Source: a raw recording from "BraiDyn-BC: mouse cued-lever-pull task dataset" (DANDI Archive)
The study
25 water-restricted, head-fixed mice were imaged over 15 sessions while learning to pull a lever with the right forelimb within 1 s of a tone and hold it for water. The collection links cortex-wide activity to movement and learning.

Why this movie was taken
It is one routine session, training day 9, not chosen for its content. Female VGluT1-Cre::Ai162 mouse, 127 days old, awake; GCaMP6s in excitatory neurons, wide-field through intact skull (population signal, not single cells). Olfactory bulbs at top, visual cortex at bottom, left hemisphere on the left. Left panel: blue-excited fluorescence, fixed contrast. Right panel: blue minus violet dF/F against each pixel's 25th percentile in the clip, -7.1% (black) to +22.8% (white); some vessel signal may remain. Clip 0-59.4 s, 199 frames, about 0.3 s each (9 raw frames averaged), from late in the session; spatial scale not recorded. Tones (0.2 s): 3.8, 8.5, 21.4, 29.2, 33.7, 38.1, 43.1, 47.8, 52.4, 58.8 s. Pulls: 0.4, 10.4, 14.0-14.3, 17.4, 21.5, 22.8-23.1, 25.5, 34.6, 55.2 s. Pulls after the 21.4 and 33.7 s tones were too short; the other tones were missed. No water, no licks detected. Load-sensor movement (2 s means) is highest at 14-16, 22-24 and 34-36 s.

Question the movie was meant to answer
Does activity across the dorsal cortex change around tones, lever pulls or body movements, and if so where and when?

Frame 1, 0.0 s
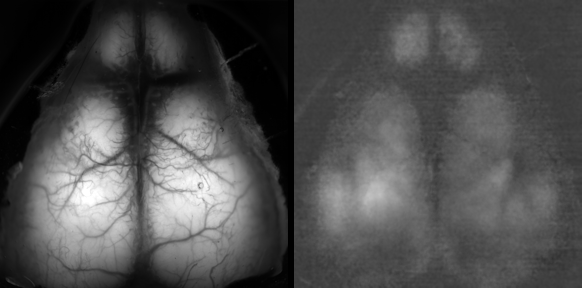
The dorsal cortex of this awake mouse is filmed through intact skull as paired sheets of excitatory neurons, with the olfactory bulbs in front, frontal motor areas behind them, then somatosensory and, at the back, visual cortex. VGluT1-Cre restricts GCaMP6s to glutamatergic cells, so brightness follows calcium entering as they fire, summed over many cell bodies and much neuropil; the sensor's slow decay smears brief bursts over a second or so. In other work, right-forelimb commands arise largely in left motor cortex and touch and proprioception return to left somatosensory cortex, while whisking and posture shifts engage both hemispheres. The clip tests whether tones, mostly ignored here, or unrewarded pulls and body movements recruit these areas.

The cortex is already moderately and unevenly active. Left parietal cortex, probably somatosensory, carries the strongest signal, with a second patch lateral to it; their right counterparts are weaker, including a narrow oblique patch. Frontal areas and both bulbs are mildly raised, and posterior visual cortex is near its baseline. A pull comes at 0.4 s, so the left bias could reflect forelimb movement beginning before lever detection, but it could equally be residue from earlier movement or spontaneous activity; one frame cannot decide.

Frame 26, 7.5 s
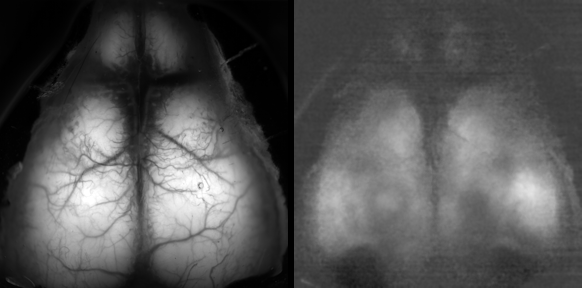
Excitatory populations on both sides fire in repeated, roughly mirror-image bursts, and the pull and the tone each coincide with a brief spread across almost the whole cortex. By 0.6 s, just after the 0.4 s pull, paired parietal patches with oblique arms, probably limb and trunk somatosensory cortex, are active on both sides (12% left, 10% right) along with the bulbs, which fits movement feedback. This near-equal response weakens the earlier suggestion that the left bias was a right-forelimb signal. Frontal motor and far lateral cortex then burst at 1.2-1.5 s while parietal activity fades, longest on the right.

By 2.4 s medial parietal cortex is below baseline, probably from reduced firing, though leftover haemodynamic signal could deepen the dip. Frontal and lateral areas are strong again by 3.0-3.6 s, so the 3.8 s tone did not start that burst. At 4.2 s, however, activity flattens into a nearly uniform rise that includes parietal and visual cortex and the bulbs; the tone, or a startle or arousal change it triggers, could cause this. By 5.1 s most of the cortex is quiet. After partial bursts, activity builds from 6.6 to 7.5 s, strongest in right lateral cortex, with no tone or pull, so shared arousal or undetected whisking could also drive bursts.

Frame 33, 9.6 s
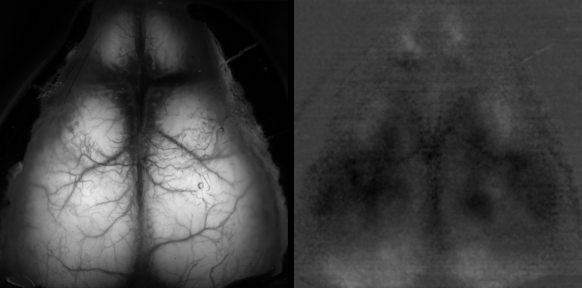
Excitatory populations are recruited across essentially the whole dorsal cortex just after the missed 8.5 s tone, then activity retreats to visual cortex and dies away. The burst building earlier peaks at 7.8 s in lateral and frontal motor cortex on both sides, strongest on the right, and is still moderate at 8.4 s while posterior visual cortex is slightly below baseline. At 8.7 s, within half a second of the tone, nearly every area is raised together: visual cortex jumps from about -1 to 10%, parietal cortex from about 4 to 12%, and both bulbs from below baseline to about 3%. By 9.0 s frontal and lateral populations have faded and visual cortex alone is still climbing.

This resembles the even rise after the 3.8 s tone. In other work, sound-evoked activity in mouse visual cortex was explained by small body movements the sound elicited (PMC9905016), so a startle-like movement or arousal change is a likelier link than hearing itself, though two tones cannot exclude coincidence. By 9.6 s parietal and lateral cortex are well below baseline, with weak activity left in visual cortex, the bulbs and paired anterolateral patches. A fall this quick suggests firing dropped sharply; blood-volume changes could deepen it. Motor cortex shows no broad build-up 0.8 s before the 10.4 s pull.

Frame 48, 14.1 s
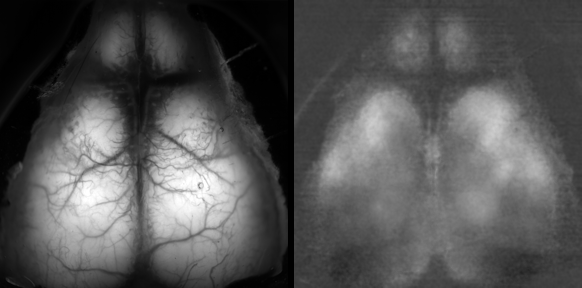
Excitatory populations in both hemispheres build a large, self-generated activation before and into the 14.0-14.3 s pulls, with no tone to trigger it. The 10.4 s pull recruits far less: at 10.2 s left motor cortex is only faintly raised, alongside small left lateral and right parietal patches. At 10.5 s modest activity (about 4-7%) spreads over parietal and lateral cortex on both sides, slightly stronger on the right, and by 11.1 s frontal cortex is below baseline. This weak, bilateral response does not establish a right-forelimb signal.

Parietal cortex is deeply low at 11.4-12.0 s, when paired medial frontal patches rise slightly. At 12.3 s frontal motor and far lateral cortex, probably whisker or orofacial somatosensory areas, switch on strongly within one 0.3 s step. Activity then fluctuates and joins into a continuous band by 13.2 s as the bulbs rise, and parietal cortex fills in only at 14.1 s; posterolateral visual cortex stays low.

Its symmetry and lead of more than 1 s suggest arousal, whisking or postural movement, perhaps with preparation, rather than the forelimb command alone. Load-sensor movement is still low at 12-14 s and high from 14 s, so large body movement probably joins late. The new midline signal may be vascular.

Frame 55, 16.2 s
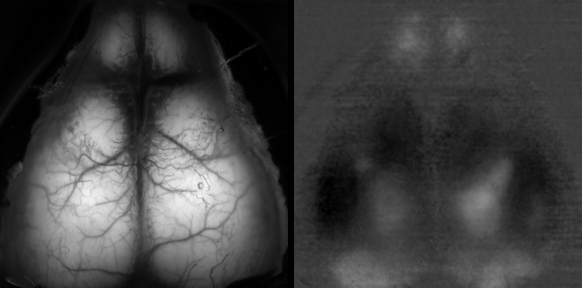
Activity passes from frontal motor and far lateral cortex to parietal body somatosensory cortex as the 14.0-14.3 s pulls end and whole-body movement continues. By 14.4 s, within one frame, paired parietal patches rise sharply with oblique arms reaching forward and outward, matching the usual position of the trunk, hindlimb and forelimb maps; frontal activity is already falling.

Motor-then-sensory order suggests touch and proprioceptive feedback from limb and postural movement, although top-down input could contribute. The right side stays stronger, so right-forelimb feedback alone does not explain it. Visual cortex also rises from 14.4 s and the bulbs peak around 14.7-15.0 s, perhaps with arousal and sniffing.

The parietal populations then fade slowly, consistent with continuing movement plus sensor decay. By 16.2 s frontal and lateral cortex, especially left lateral, lie well below baseline, probably from reduced firing deepened by residual blood-volume signal. The midline signal, strongest at 14.4 s, traces vessel-like lines, supporting a vascular or motion origin.

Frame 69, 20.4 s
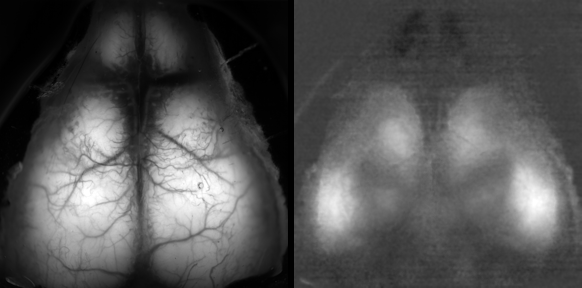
Excitatory activity moves between two bilateral networks: parietal body somatosensory cortex, and frontal motor plus far lateral cortex. Lateral cortex rebounds from its deep low within 0.6 s by 16.8 s, too fast for slow blood-volume recovery alone, so firing probably resumed. At the 17.4 s pull both networks light together in one 0.3 s step: far lateral cortex reaches 11-13%, frontal motor 7-8%, and parietal patches jump from 2 to 9% on both sides. The frontal-lateral part fades by 17.7 s while the parietal patches persist, so they had not simply been fading. Limb feedback may contribute, but the hemispheres respond almost equally, which does not favour a purely right-forelimb signal.

By 18.9 s parietal cortex has dropped below baseline while compact frontal and lateral patches intensify; the bulbs have also fallen, separating them from this network. After partly fading at 19.8 s, the frontal-lateral pair surges again by 20.4 s, slightly strongest in right lateral cortex. That is 1 s before the next tone, so the tone cannot be its cause. A pull follows at 21.5 s, so preparation is possible, but similar bursts occurred earlier without pulls; whisking, orofacial movement or arousal could equally drive it.

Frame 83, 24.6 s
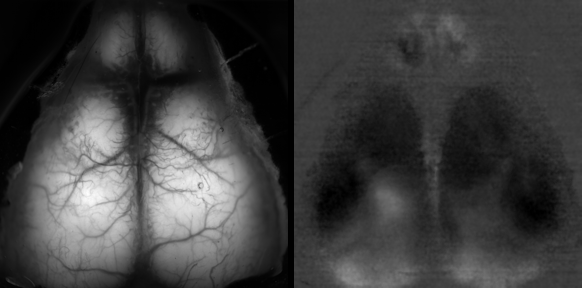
Excitatory populations are recruited almost everywhere just after the 21.4 s tone and 21.5 s short pull, after which visual cortex stays strongly active for more than 2 s. By 21.0 s, before the tone, the far lateral patches have faded into an anterolateral band and small medial visual patches are rising. At 21.6 s nearly all cortex is raised, visual cortex jumping from about 2 to 12% and parietal cortex to about 10%; by 21.9 s frontal and lateral areas have collapsed and visual cortex nears 18%. The even rise followed by a visual phase repeats the pattern at 8.7-9.0 s, strengthening a tone link, although here the pull is a confound. The bulbs rise, fall and rise again while visual cortex stays high, so they follow a separate drive, perhaps sniffing.

The anterolateral band, probably orofacial or forelimb sensorimotor cortex, returns by 22.5 s, before the 22.8-23.1 s pulls. Nearly all cortex is raised again at 22.8-23.1 s, then activity concentrates in parietal and visual areas by 24.0 s. Left parietal cortex leads at 24.0 s (16% against 9%), consistent with right-limb feedback, unlike the right bias at 14.4 s. By 24.6 s frontal and lateral populations are deeply low. The vessel-like midline signal returns with movement.

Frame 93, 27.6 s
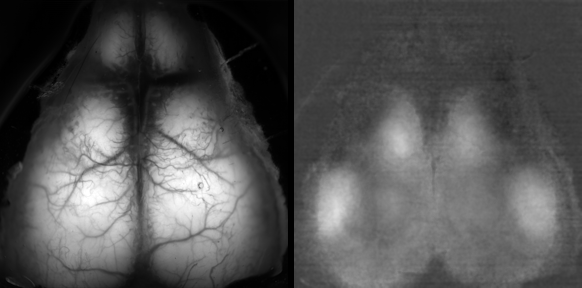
Excitatory activity again passes from anterolateral sensorimotor cortex to parietal body somatosensory cortex around a pull, then switches to the frontal and far lateral network with no task event. By 25.2 s, just before the 25.5 s pull, the anterolateral band has recovered on both sides from its deep low, while far lateral cortex stays relatively low, so these neighbours behave as separate populations. Paired parietal patches surge by 25.5 s, which fits limb and postural feedback. The right patch is at least as strong as the left, weakening my reading of the left lead at 24.0 s as right-limb feedback. Vessel-like midline signal peaks with them.

The parietal patches dim by 26.1 s, and cortex in front of them is low by 26.7 s. Frontal motor and far lateral patches then jump together by 27.0 s, slightly favouring the left, and persist at 27.6 s. No pull or tone is near, which argues against lever preparation as a general explanation for these bursts; whisking or internally generated activity remains plausible.

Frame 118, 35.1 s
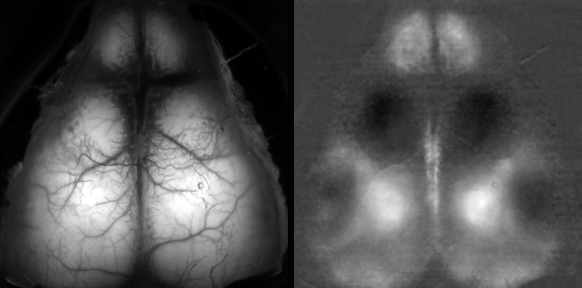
Excitatory populations are recruited across the whole cortex after both tones here, and around the pull activity again passes from frontal and lateral cortex to parietal body somatosensory cortex. Frontal and far lateral patches pulse at 27.9 and 28.5 s and are already strong again around the missed 29.2 s tone. At 29.4 s, within half a second of it, they reach about 20% while every other area rises too: parietal cortex from near 1 to about 9%, and visual cortex slightly. This follows the pattern after earlier tones, but the visual phase is weak, so the tone adds to ongoing activity rather than imposing one fixed sequence.

From 30.6 s frontal motor and lateral cortex burst repeatedly, strongest at 31.5 and 33.0 s, each spreading widely with no tone or pull, so internal state, whisking or preparation can produce similar recruitment. Parietal cortex is mostly low between bursts.

Just after the 33.7 s tone activity flattens at 33.9 s, raising nearly all cortex, and the vessel-like midline signal flares before the 34.6 s pull, suggesting body movement had begun. Parietal patches climb from 34.2 s and peak near 20% at 34.8 s, nearly symmetric, consistent with postural as well as limb feedback. By 35.1 s frontal cortex is below baseline, while visual cortex and the bulbs are raised.

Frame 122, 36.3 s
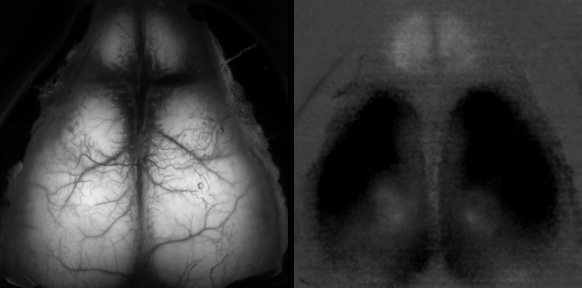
Excitatory activity collapses across the cortex after the 34.6 s pull, region by region. Frontal motor cortex is already low and deepens by 35.4 s. Far lateral cortex follows from 35.7 s, and by 36.3 s the two merge into a continuous bilateral low reaching the bottom of the display range, so its true depth is unknown. Parietal body somatosensory patches instead fade steadily to near baseline, consistent with waning limb and postural feedback plus sensor decay; the vessel-like midline signal fades with them.

Visual cortex drops by 35.7 s, flickers up posteriorly at 36.0 s, then falls again. The bulbs hold until 35.7 s and stay mildly raised, so this is not a uniform loss of light. Similar lows followed the bursts near 9, 15 and 24 s, suggesting a recurring post-activation state: probably reduced firing, with delayed blood-volume increase absorbing additional fluorescence. The symmetry argues against a purely right-forelimb effect.

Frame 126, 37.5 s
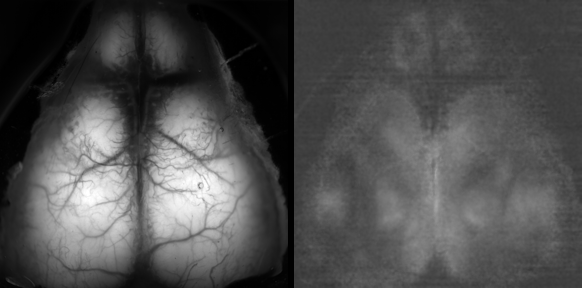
Excitatory populations recover from the deep low within about 0.6 s, but in stuttering steps. By 36.6 s the low is shallower on both sides, and by 36.9 s frontal motor and far lateral cortex are back above baseline, the right lateral side leading. At 37.2 s the whole cortex sags again: frontal and lateral areas return to near baseline, and a mirror-image pocket between the far lateral and parietal patches, probably forelimb or whisker somatosensory cortex, drops back to about -5%. It fills by 37.5 s. The pocket's later recovery suggests local circuits resume firing separately.

Slow blood-volume absorption can explain little of so fast a rebound. Uncorrected fluorescence rebounds too, so the correction did not create it; a return of firing is the likeliest reading. Small parietal patches stand out from the pocket throughout, although they also fall to near baseline at 37.2 s, which could reflect lingering postural feedback.

At 37.5 s activity is modest and widespread, including medial frontal and probably retrosplenial cortex, though the bright midline may contaminate the latter. No pull occurs and the next tone is 0.6 s away, so neither explains the rebound; changing arousal or spontaneous activity could.

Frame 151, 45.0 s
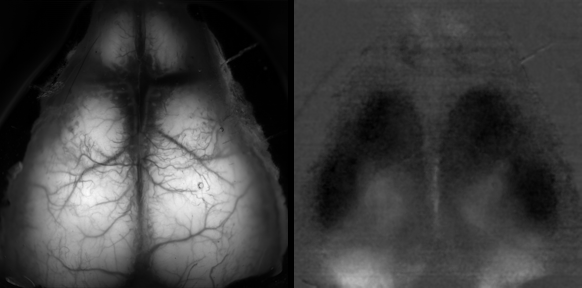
Excitatory populations spread briefly over the cortex after two missed tones and run the parietal phase twice without a detected pull, so lever movement is not required for it. At 38.4 s, just after the 38.1 s tone, nearly all cortex is weakly raised; parietal body somatosensory cortex then climbs with its oblique arms to 14% on the left and 18% on the right by 39.3 s, with visual cortex mildly raised and a vessel-like midline flare. By 39.9 s frontal and lateral cortex are deeply low, and by 41.4 s parietal cortex has joined them.

Frontal motor and far lateral cortex return abruptly at 42.0 s and peak at 42.9 s, before the 43.1 s tone, after visual cortex and the bulbs had dipped. At 43.2-43.5 s nearly all cortex is active, parietal patches reaching about 14%, and by 43.8 s only visual cortex, bulbs and moderate parietal activity remain. Visual activity outlasts the bulbs to 45.0 s as frontal-lateral cortex falls again.

Each tone so far has been followed by such a cortex-wide rise, variable in size, which supports a tone-linked movement or arousal response. Load-sensor movement is moderately raised at 38-40 and 42-44 s, so the parietal phases probably reflect postural movement without a pull.

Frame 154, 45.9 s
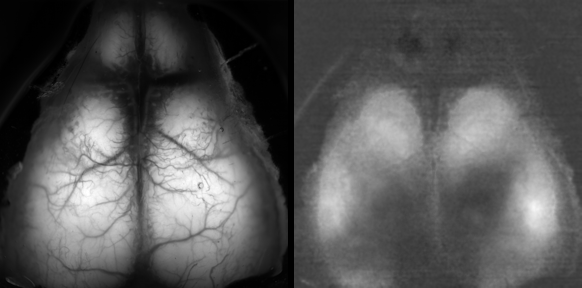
Excitatory populations in frontal motor and far lateral cortex switch from deep low to strong bilateral activity within 0.9 s, with no pull nearby and the next tone almost 2 s away. Recovery starts in small foci: by 45.3 s paired patches appear in posteromedial frontal cortex and far lateral cortex, the right lateral one strongest. By 45.6 s activity occupies more anterior and lateral frontal cortex and joins the lateral patches in a band; by 45.9 s both regions are strong, with right lateral cortex peaking. The mirror-image spread fits callosal or shared thalamic and arousal drive, perhaps with whisking or orofacial movement.

Parietal body somatosensory cortex moves oppositely, falling well below baseline at 45.6 s and then partly recovering. Local inhibition or lost input could explain this, but such a fast dip may include correction artefact. Visual cortex fades and the bulbs dip, again separating from the frontal-lateral network.

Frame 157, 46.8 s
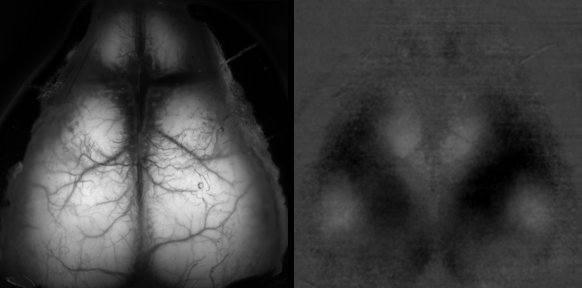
Excitatory populations end the frontal-lateral burst within about 0.6 s without handing activity to parietal body somatosensory cortex. At 46.2 s frontal motor cortex is already fading, while the lateral focus stays strong and, on the left, spreads medially. By 46.5 s both regions have shrunk, and by 46.8 s anterolateral sensorimotor cortex is deeply low on both sides, deepest on the right, where the low extends into parietal cortex.

Paired posteromedial frontal and lateral patches persist weakly, close to where recovery began at 45.3 s. They probably belong to the whisker motor region and whisker somatosensory cortex, which in other work receives an extensive projection from whisker motor cortex (PMC10860602). No pull is near, and load-sensor movement is low at 46-48 s, so the missing parietal surge fits the idea that the parietal phase depends on body movement. The tone is still 1 s away. So steep a fall is fast for GCaMP6s decay alone, so reduced firing may be exaggerated by blood-volume or correction effects.

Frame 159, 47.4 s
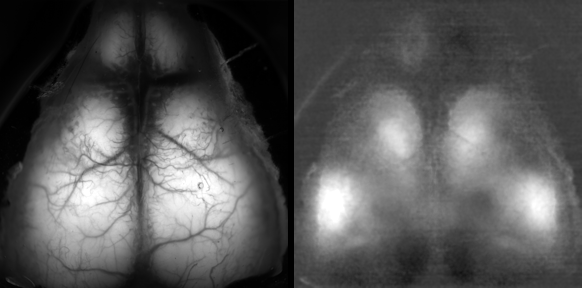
Excitatory populations in posteromedial frontal and far lateral cortex reignite on both sides within 0.3 s, in the same foci that stayed weakly active through the low at 46.8 s, so these cells probably only paused. By 47.1 s both pairs are strong, which fits linked whisker motor and whisker somatosensory areas. A shared thalamic or arousal drive is at least as likely as one focus driving the other: in other work, silencing whisker motor axons left whisking activity in whisker somatosensory cortex intact, while silencing thalamic inputs reduced it (PMC10860602).

By 47.4 s the frontal pair has levelled off while left lateral cortex climbs to the top of the display range. It slightly exceeds the right, so the side that leads varies from burst to burst. Anterolateral cortex between the foci recovers only modestly, parietal pockets fill late, and paired posteromedial patches, probably medial visual or retrosplenial cortex, fall below baseline. The left bulb is faintly raised without the right.

The tone is still 0.4 s away, no pull is near and load-sensor movement is low, so none of these drives this burst; whisking or internal dynamics might.

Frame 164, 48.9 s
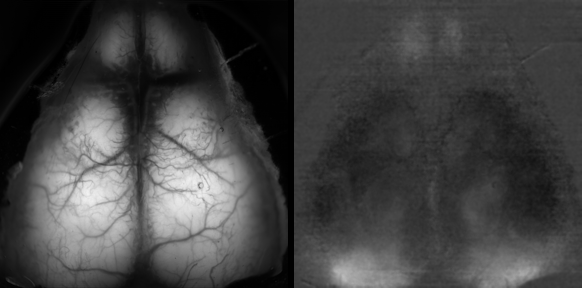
Excitatory activity leaves the frontal and far lateral foci, spreads briefly across nearly the whole dorsal cortex, then retreats to visual cortex around the missed 47.8 s tone. The foci are already fading at 47.7 s as the posteromedial low fills, so this handover may begin before the sound; 0.3 s averaging cannot settle it. By 48.0 s activity is broad and nearly even, and by 48.3 s frontal cortex has dropped while paired parietal patches, visual cortex and both bulbs stand out.

Parietal cortex fades next, and by 48.9 s a bilateral low covers frontal and lateral cortex while posterior visual cortex stays high and the bulbs weaken. Every tone so far has been followed within about half a second by such an even rise, and here, as after the 8.5, 21.4 and 43.1 s tones, visual cortex outlasts it. This supports a tone-linked arousal or startle-like movement response, although eye movement could add to the visual phase. No pull is detected, and load-sensor movement is low, so this modest parietal phase needs neither lever movement nor, probably, vigorous body movement.

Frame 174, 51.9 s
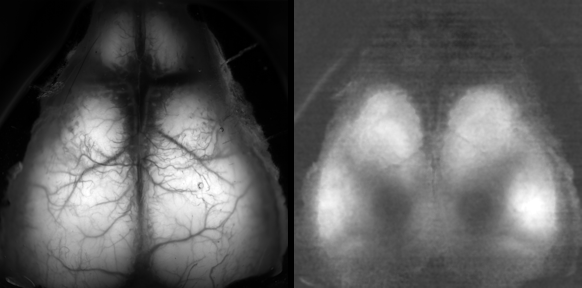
Excitatory populations climb out of another deep low into a strong frontal and far lateral burst, by a different route from the one at 45.3 s. At 49.2-49.5 s somatosensory cortex on both sides reaches the display floor, and visual activity is fading. Anterolateral frontal cortex begins to recover by 49.8 s. At 50.1 s frontal motor, anterolateral and far lateral cortex jump together from below baseline to 8-14% within 0.3 s. The burst then narrows: by 50.4-50.7 s mainly a bilateral anterolateral band, probably orofacial and forelimb sensorimotor cortex, remains active with the bulbs, the left more than the right, which suggests sniffing or orofacial movement.

By 51.0 s activity has moved to more medial frontal motor cortex and left far lateral cortex. The right lateral population joins by 51.3 s and is strongest by 51.9 s, so the sides share the burst but not its exact timing. Parietal cortex stays comparatively low, and the bulbs fall away as the burst grows, again showing separate drive.

No pull is near, and the 52.4 s tone is still 0.5 s off, so whisking, arousal or internal dynamics are likelier causes.

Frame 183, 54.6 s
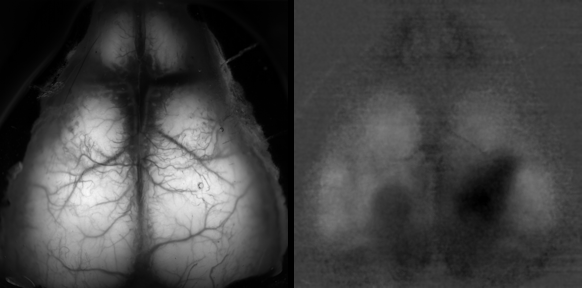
Excitatory populations are briefly recruited almost everywhere around the missed 52.4 s tone, then the left hemisphere alone stays strongly active before the frontal and far lateral foci return. Those foci are strong at 52.2 s; by 52.8 s activity is broad, with visual cortex and both bulbs raised, as after earlier tones, but left anterolateral cortex already leads. At 53.1 s left anterolateral, forelimb-arm and far lateral cortex hold about 15-17% while their right counterparts fall to about 5%, a departure from the usual mirror symmetry lasting roughly one 0.3 s frame. Left sensorimotor cortex controls the right forelimb, so a grip or pull attempt too weak to register is possible, although a one-sided face or paw movement would look the same.

By 53.4 s both pairs of foci stand out again, without the deep low seen at 49.2 s. They dim at 53.7 s, strengthen at 54.0 s and are weak by 54.6 s, so this linked circuit probably re-ignites as it did at 47.1 s.

Right parietal somatosensory cortex, including its oblique arm, meanwhile falls to about -6%, while the left low is shallower. With a right-forelimb pull 0.6 s away, this could be lateralised preparation or ipsilateral suppression, but a single instance leaves spontaneous dynamics plausible.

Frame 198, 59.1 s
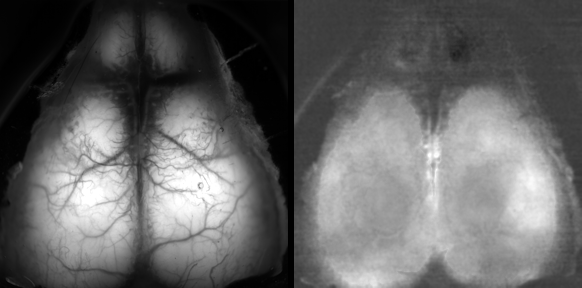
Excitatory populations run the frontal-lateral to parietal sequence around the 55.2 s pull, then burst again and are recruited almost everywhere after the last tone. Frontal motor and far lateral foci re-ignite at 54.9 s, just before the pull; at 55.2 s bilateral parietal and posterolateral somatosensory cortex becomes strongly active, and parietal patches peak at 55.5 s as frontal cortex returns to baseline. The right side, deeply low at 54.6 s, takes full part, so that low did not carry into the pull as sustained ipsilateral suppression. By 56.1 s activity has narrowed to the parietal patches and bulbs, consistent with limb or postural feedback and perhaps sniffing.

Anterolateral sensorimotor bands and the bulbs are active at 57.6 s, then medial frontal and far lateral foci by 58.2 s as parietal cortex stays low. This repeats the route seen at 50.4-51.9 s without a pull, suggesting a recurrent orofacial or arousal-linked sequence. The bulbs meanwhile fall well below baseline by 58.8 s.

At 59.1 s, 0.3 s after the tone, nearly all cortex is high, strongest in right lateral cortex, with the bulbs still near baseline. The same even rise has followed every tone, so a tone-linked arousal or movement response is likely; the bright midline signal suggests a vascular or movement contribution.

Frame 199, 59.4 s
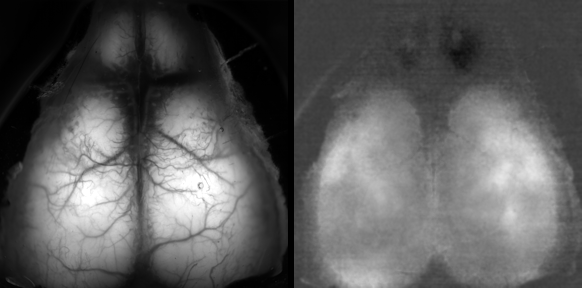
Excitatory activity stays raised over the whole cortex as its peak shifts from far lateral to anterolateral sensorimotor cortex within 0.3 s, about 0.6 s after the last tone. The right far lateral population that dominated at 59.1 s falls from 19 to 12%, while the anterolateral bands hold at about 15-16% on both sides. On the right a more medial focus, probably in forelimb or whisker somatosensory cortex, and a small posterior parietal focus now stand out; left posterior visual cortex remains strong, though lower.

The vessel-like midline signal vanishes while cortex stays active, so a vascular transient or brief movement may have inflated the previous frame but cannot explain the remaining pattern. The bulbs, especially the right, lie below baseline, which argues against the sniffing-like recruitment seen after other tones.

The clip ends before any pull or later low. Across it, each of the ten tones is followed within about half a second by a brief cortex-wide rise of varying size, and parietal activity accompanies pulls and body movement. Similar bilateral bursts without either suggest that internal state or undetected movement also drives the cortex.

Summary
Excitatory neurons across the dorsal cortex fire in brief, mostly mirror-image bursts, reported by GCaMP6s as population calcium. Three patterns recur. Frontal motor and far lateral (probably whisker or orofacial somatosensory) cortex burst together, for example at 3.6, 7.8, 12.3, 20.4, 27.9, 33.0, 42.9, 45.9, 47.4 and 51.9 s, often with no tone or pull. Parietal body somatosensory cortex surges around several pulls (0.6, 14.7, 25.5, 34.8, 55.5 s), but also without one (39.3, 43.5 s). And after each of the ten tones nearly all cortex rises together for a fraction of a second (4.2, 8.7, 21.6, 29.4, 33.9, 38.4, 43.2, 48.0, 52.8, 59.1 s), sometimes leaving visual cortex active afterwards.

Frontal and lateral cortex often falls below baseline after activity, as at 16.2, 24.6, 36.3 and 49.2 s, then recovers within about a second. Reduced firing probably dominates these lows, with blood-volume or correction error possibly deepening them. Callosal links, shared thalamic input and arousal could explain the symmetry.

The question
Yes, for all three, with overlap. Tones: within about half a second of every tone, over 90% of cortex exceeds 2% above baseline, more than expected by shifting the tone times along the clip (p about 0.01); a clip of the same mouse on day 12 gives a similar result. The size varies, and some bursts begin before the tone. Sound-elicited movement or arousal is the likely link, since in other work small body movements explained sound-evoked visual cortex activity (PMC9905016). Body movement: parietal signal follows the load sensor (2 s means, r about 0.84 left and 0.89 right), whereas the frontal-lateral network does not. Pulls: frontal-lateral then parietal activity surrounds the 14.0, 34.6 and 55.2 s pulls, both hemispheres taking part; the 10.4 s pull brought only a weak bilateral response, and no consistent left-motor signal marks right-forelimb pulls. Similar widespread rises also occur without events (28.5, 31.5, 33.0 s). With few trials, no rewards and no video here, cause remains unresolved.

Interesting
1. Posteromedial frontal and far lateral foci stay weakly active through a low at 46.8 s and reignite by 47.1 s; across the clip they rise and fall together (r 0.95 on each side). They may be whisker motor and whisker somatosensory areas. I am confident they co-activate, but unsure of their identity or whether one drives the other. Whisker video, sensory mapping and silencing one focus would test this.

2. At 53.1 s, after a missed tone, left anterolateral and forelimb cortex is near 17% while the right is near 5%, by far the largest hemispheric difference in an otherwise symmetric clip. A failed right-forelimb attempt or a one-sided face movement could cause it. I am confident of the asymmetry, not its cause. Paw and face tracking would help.

3. The bulbs part from cortex, lying below baseline at 18.9-20.1 and 58.8 s while cortex is active, but joining the anterolateral band at 50.4 and 57.6 s. Breathing or sniffing could drive them separately. I am fairly confident of the dissociation, but its respiratory origin is a guess; recording respiration and a calcium-insensitive control would test it.

